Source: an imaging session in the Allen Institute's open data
# One piece of visual cortex, a different cast of cells for each kind of scene

A neuron 178 µm below the surface of this mouse's visual cortex did almost nothing for the first ten minutes of the recording. Drifting stripes left it quiet. When small spots began to flash on the screen, it produced 25 bouts of firing a minute until they stopped. It ignored the photographs and the film that followed. When the spots returned, it resumed at 25 a minute.

That cell is an extreme case of the rule in this volume of cortex. Each kind of visual input recruited its own minority of excitatory neurons, and largely the same minority came back when the input did. Two other things varied in an animal that looked as if it was doing nothing. Its eye wandered, which changed the responses to small stimuli. And while its pupil was narrow, brief surges of activity filled the fibres between the cells, yet made few cell bodies fire strongly.

## The circuit and the experiment

Layer 2/3 of primary visual cortex receives input from layer 4 and the thalamus, mixes it with signals from neighbouring cortex and higher areas, and passes the result on. Its excitatory pyramidal cells are known to fire sparsely, under strong local inhibition. Each has a receptive field, the region of the visual scene that drives it.

This session, from the Allen Institute's V1 Deep Dive project, followed such cells for an hour in a five-month-old male mouse. The cells made the calcium indicator GCaMP6s, which brightens after spikes. Six planes, 146 to 226 µm deep and about 400 µm wide, were each imaged six times a second. Many cells showed in more than one plane, and the 2,041 outlines amount to about 1,461 neurons. A "transient" below means a clear step up in a cell body's brightness, probably several spikes. The glow of the surrounding axons and dendrites, called the neuropil, is treated as a separate signal.

The head-fixed mouse had no task and ran only 5% of the time. It saw five kinds of stimulus, each in two blocks 15 to 44 minutes apart:

- drifting stripes filling the screen (the full grating), two seconds at a time;
- the same stripes in a patch about 30° across, placed over the cells' receptive fields;
- scattered bright and dark spots about 9° wide;
- natural pictures, changing three times a second in fixed orders, 12 in the first block and 118 in the second;
- a two-minute natural film, repeated.

There were also five minutes of plain grey. The standard properties were present. At least 16% of cells were tuned to the direction or stripe width of the full grating, and 19% to those of the patch. A quarter distinguished among pictures, 55% followed the film repeatably, and 13% had a receptive field that the spots could map.

## Each kind of stimulus has its own cast

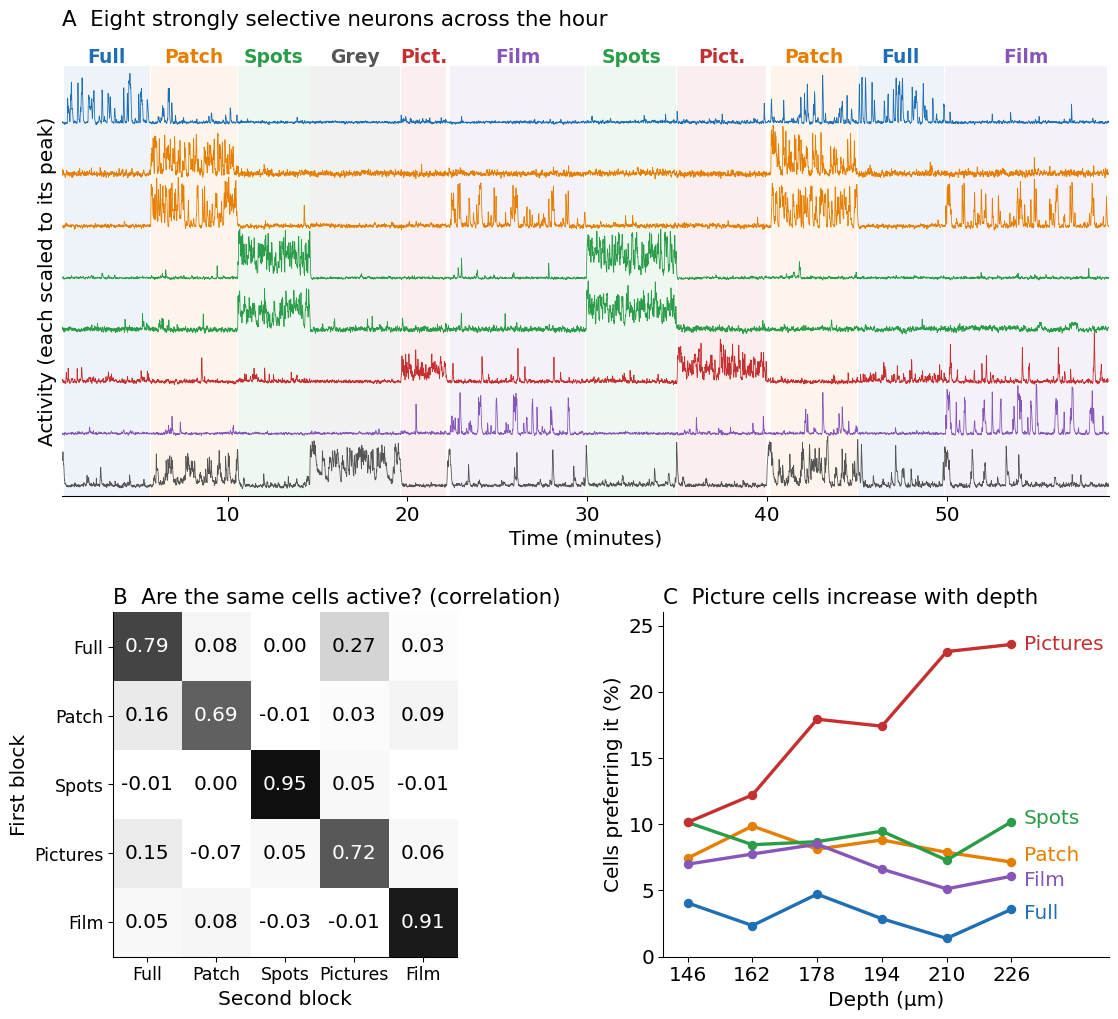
Panel A shows eight of the most selective cells, and panel B describes the whole population. A cell's mean activity in one block predicted its activity in the other block of the same kind, with correlations across cells of 0.69 to 0.95. It said almost nothing about a different kind: the average correlation was 0.05. The only sizeable link, up to 0.27, joined the full grating and the pictures, both of which fill the screen with contrast.

In the first round of blocks, 556 cells gave at least two transients a minute to some stimulus. Pictures were the favourite of 207, spots of 131, the patch of 101, the film of 74 and the full grating of 43. In the second round, 79% kept their favourite, against 25% expected by chance. They were typically four to seven times more active for it than for the rest, and two to three times more than for the runner-up. The contrast between same and different kinds was unchanged when the mouse was still and its pupil narrow. Slow drift cannot explain it, because each cast returned after other casts had taken their turn.

The casts did not exclude one another. Averaged over both rounds, 450 cells were active for just one kind and 188 for two or more, slightly more overlap than chance would give. The other 56% reached that level for nothing. That share fell to 37% in the brightest quarter of the field, so shadows from blood vessels probably hide some firing. Nor was every cast loyal to a whole category. The cells driven by twelve pictures were largely those driven by 106 others (correlation 0.70), but the two halves of the film recruited rather different cells (0.31). The film's cast is mostly a collection of cells waiting for particular scenes.

The spot cells matter for a practical reason. Two thirds of them had a mappable receptive field, as one might expect of cells that like spots, but only 8% of patch cells and 5% of film cells did. A map made with spots therefore describes a special subset of this layer. The cell in the opening paragraph was odd even among them: in both blocks it answered bright spots in two separate regions about 30° apart.

The Allen Institute's earlier survey also found that responding to one stimulus type poorly predicts responding to another (de Vries and colleagues, 2020). A likely mechanism is a high firing threshold combined with inhibition that grows with the total input. A cell then fires only when size, contrast and timing all suit it. Separate cell types are not required, and this recording does not demonstrate any.

## Picture cells become commoner with depth

Only one cast changed over the 80 µm of depth (panel C above). Picture cells made up 10% of neurons in the top plane and 24% in the bottom one. The rise appeared in both rounds, from 7% to 21% in the first and from 14% to 26% in the second. The other four casts showed no trend. Measurement noise was the same at all depths, and the gradient held among dim cells and bright cells alike. It concerns how strongly pictures drive cells: the share that could tell pictures apart changed much less.

Deeper layer 2/3 cells are known to receive more input from layer 4 and to respond more robustly (Weiler and colleagues, 2022). A general increase in responsiveness would have enlarged every cast, however. My guess is that the extra layer 4 input matters most when the whole scene changes abruptly, where fast excitation must outrun inhibition.

Sideways, the casts were intermingled. Active cells within 50 µm shared a favourite 26% of the time, against 25% for random pairs. The film responses of close neighbours correlated at 0.03 or less, hardly more than those of distant cells. The visual map was present but rough. Receptive fields moved about 6° horizontally and 3° vertically per 100 µm of cortex, and the typical cell lay 8° from its predicted place.

## A few cells prefer an empty screen

Thirty-nine neurons, 2.7% of the total, worked in reverse (bottom trace in panel A above). They gave about five transients a minute on plain grey, when the population averaged 0.3. The preference held at other times too. In the short pauses between blocks, their signal was ten times that of the other cells. Compared with the few blank trials, the full grating cut their activity by about 70% and the patch by about 60%. They were active on grey whether the mouse ran or sat.

So a noticeable part of this layer's "spontaneous" activity comes from particular cells that vision turns down. They could inherit this from the suppressed-by-contrast neurons known in the retina and thalamus. They could also be unusually excitable cells that fire whenever visually driven inhibition is lifted. The session cannot separate the two.

## Enlarging a grating changes the cells but keeps the message

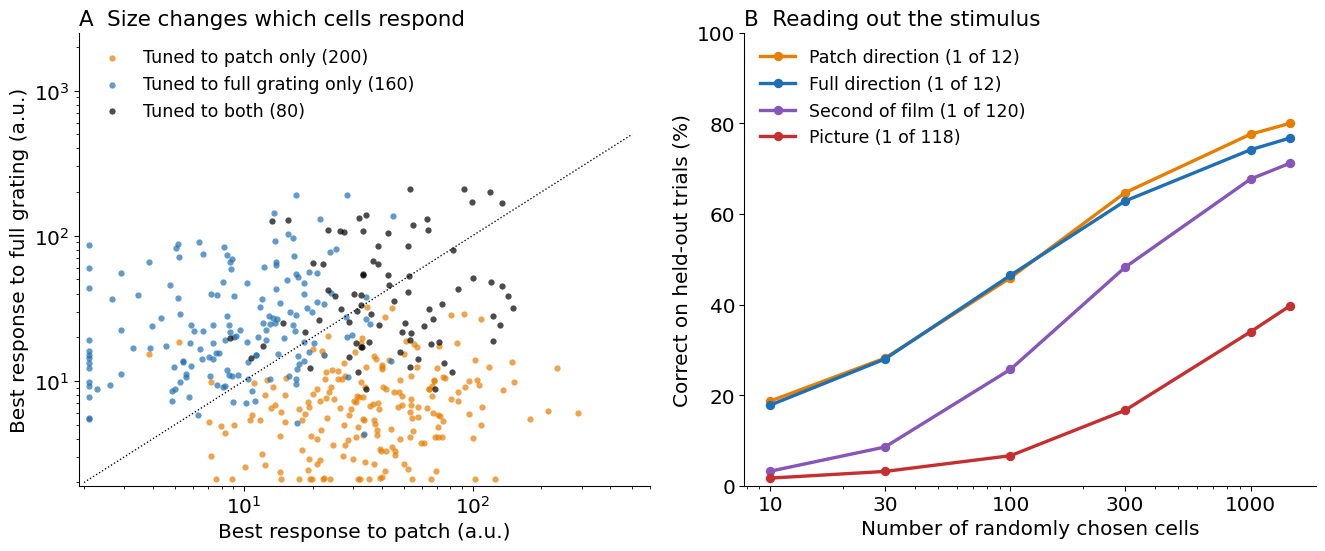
The patch drove the population twice as hard as the full grating, at 1.0 against 0.5 transients per cell per minute. On held-out trials, 74% of the cells that responded to the patch lost more than half their response when the same stripes filled the screen. Trial-to-trial variation alone produced such a loss in about a third. One cell gave about ten transients a minute in the patch blocks and none in either full-grating block. This is surround suppression. In mouse layer 2/3 it is known to depend partly on somatostatin interneurons, which pool excitation over a wide area (Adesnik and colleagues, 2012).

The large grating did more than suppress, though. Of the cells that responded to it, 61% lost more than half their response when it shrank to the patch, against about a quarter from variation alone. In all, 200 cells were clearly tuned only to the patch, 160 only to the full grating and 80 to both (panel A). Some full-grating cells probably had receptive fields that the patch missed, since 30% of mapped fields lay more than 15° from the group's centre. Others may need excitation from the surround.

Despite this turnover, direction was encoded in the same way. Cells tuned to both sizes kept their preferred orientation to within a median of 5°. A simple readout of all cells identified one of twelve directions on 80% of patch trials and 77% of full-grating trials. Trained on one size and tested on the other, it still scored 75%. Without the 80 shared cells it scored 62–65%, so many cells must keep a weak, correctly tuned response at the size they dislike. This fits a circuit in which a cell's inputs fix its orientation preference and the surround sets its gain.

Sparse firing makes fine detail costly to read (panel B). Thirty random cells identified which of the five kinds of stimulus was showing 70% of the time from three seconds of activity, and 100 cells reached about 90%. Direction needed 100 cells to reach 46% and 300 to pass 60%. The whole population identified the exact second of the film 71% of the time. It identified one of 118 briefly shown pictures 40% of the time, and accuracy was still rising with cell number. The repeated order helped: trained on one order of pictures and tested on the other, the readout scored 20–30%.

## The wandering eye accounts for some apparent noise

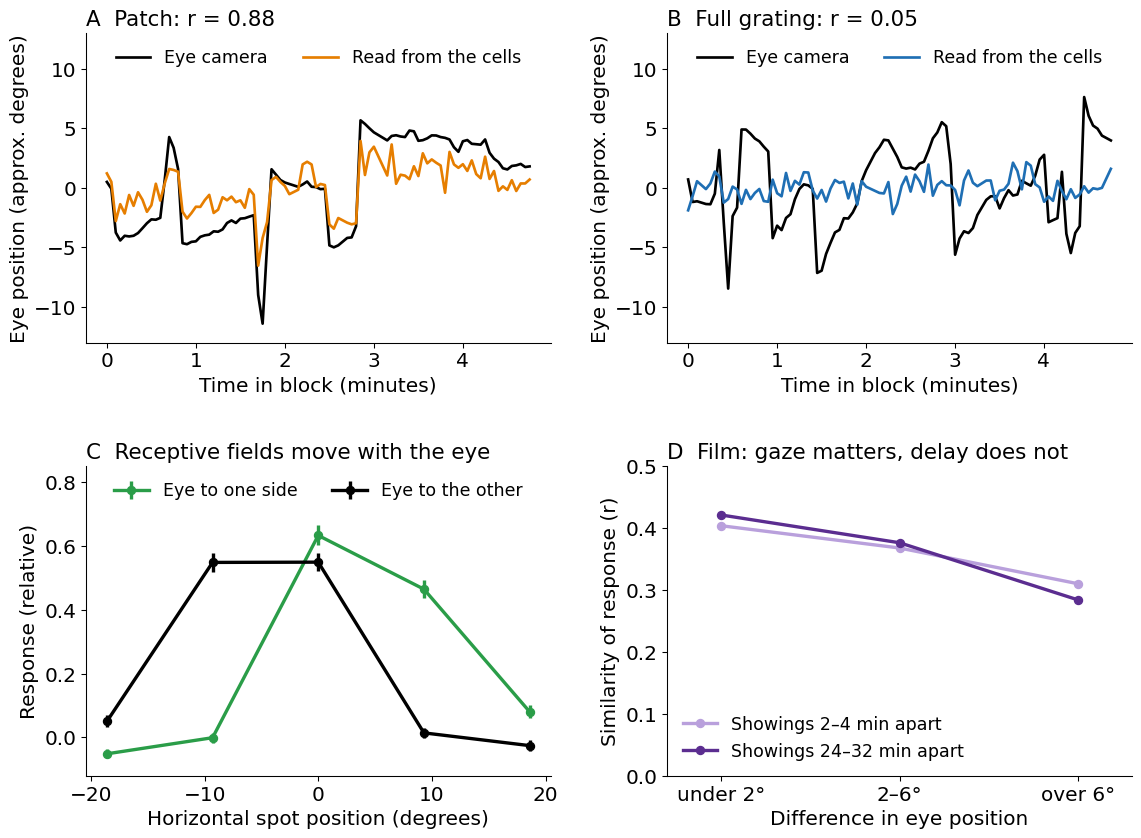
The mouse's eye jumped about three times a minute and drifted between jumps, and receptive fields travelled with it. Between the two outer thirds of eye positions, fields shifted across the screen by a median of 9°, and about 90% of 181 mapped cells shifted the same way (panel C). Judged by that shift, the eye covered roughly 15° horizontally, half the width of the patch.

The effect on patch responses was widespread. Eye position altered the response of 43% of patch-tuned cells, after allowing for pupil size, though it explained only about 6% of the average tuned cell's trial-to-trial variation. Some gained as others lost. The population tracked the eye so well that a readout trained on one patch block recovered eye position in the other, 34 minutes away, with a correlation of 0.88 (panel A). One hundred random cells reached 0.65.

This could mean that the cortex receives a signal reporting where the eye points. The full grating argues against that. The eye moved nearly as much during it, yet only 6% of tuned cells were affected and the readout failed, at 0.05 (panel B). A screen full of stripes looks much the same wherever the eye rests, whereas the edge of a patch slides on and off receptive fields. The cells were most likely reporting a changed retinal image.

The film showed the same dependence (panel D). Two showings of the same second evoked patterns that correlated at 0.42 when the eye was within 2° of the same position, and at 0.30 when it differed by more than 6°. Elapsed time made no difference: the correlation was 0.36 for showings a few minutes apart and 0.36 for showings half an hour apart. Over this span the code was stable, and part of its seeming unreliability came from the eye.

## Surges fill the neuropil when the mouse is calm

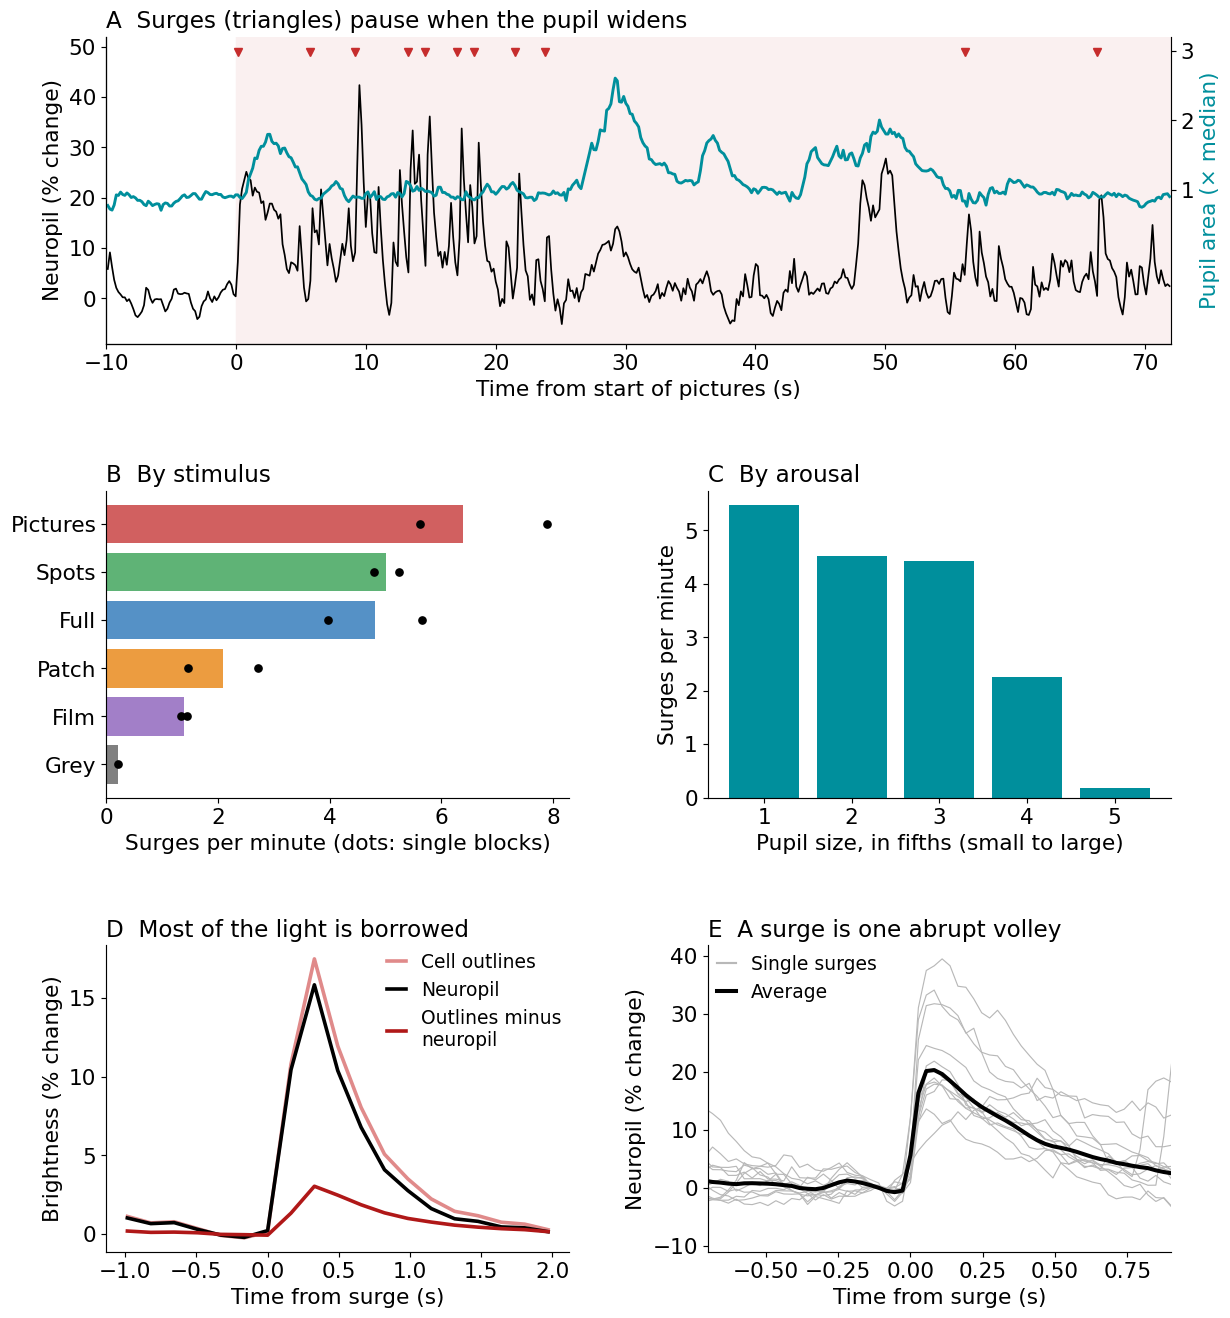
On about 185 occasions during the stimulus and grey blocks, at least a quarter of the cells seemed to light up within a third of a second. Independent cells would never have exceeded a tenth. In these surges, the largest of a continuous range of events, the neuropil brightened across all six planes by 16% on average. It lost half of that within about a third of a second. Surges sometimes came in runs (panel A): 40% followed another within five seconds, against 30% by chance.

Their rate depended on the stimulus (panel B). There were 6.4 a minute during pictures, 5.1 during spots and 4.8 during the full grating. The patch produced 2.1 a minute and the film 1.5, and the five grey minutes held only one surge. The full grating thus provoked more surges than the patch while driving cell bodies less. Stimulation may not be essential, since several more fell outside the blocks, when the screen was presumably blank.

Arousal nearly abolished them (panel C). When the pupil was in its widest fifth there were 2 surges, where 34 would be expected by chance. Only one came during running. They avoided eye jumps, and nearly every part of the field brightened together, which argues against movement of the brain.

The apparent mass firing was largely borrowed light (panel D). Cell outlines brightened by about 17%, but removing the neuropil's contribution left only 3%, or about 6% with a milder correction. Just 1.8% of cells gave a clear transient during a surge, against 1.1% at other moments in the same blocks. The remainder faded more slowly than the neuropil, as a cell body's own signal does, so many more cells may have fired a single spike. Still, the message survived: the direction of the full grating was read about as well on trials with a surge as on those without.

Each surge was one abrupt volley (panel E). The six planes, scanned in turn, together sample the neuropil 36 times a second, and show it climbing in about 50 ms to a brief peak near 20%. Only 4% of surges were followed by a step even half as large 0.2 to 0.35 seconds later. There was a much fainter rhythm, however. During the full grating the neuropil rippled at about 3.7 Hz, and a surge typically came just over a quarter of a second after a small crest, following a lull.

Visual stimuli are known to evoke a 3–5 Hz rhythm in awake mouse cortex, which reduces responsiveness and has been tied to the thalamus (Einstein and colleagues, 2017; Nestvogel and McCormick, 2022). My guess is that a surge is one outsized beat of it. Synchronous input met by strong inhibition would light up fibres while letting few cell bodies burst. Some related indicator mouse lines also have brief epileptiform events that can appear mainly in the neuropil (Steinmetz and colleagues, 2017). Those are usually weak or absent in visual cortex, but they cannot be excluded without electrical recording.

## What this one session supports

These results come from one hour in one mostly resting mouse, with no view of its inhibitory cells. The firmest are the returning casts, the direction code shared across sizes and the effect of eye position, each of which held on separate blocks or trials. The depth gradient needs confirming in other animals, and the origin of the surges is open. In this volume, the kind of scene largely decided which few cells fired, while stable tuning within that group conveyed what the scene contained.

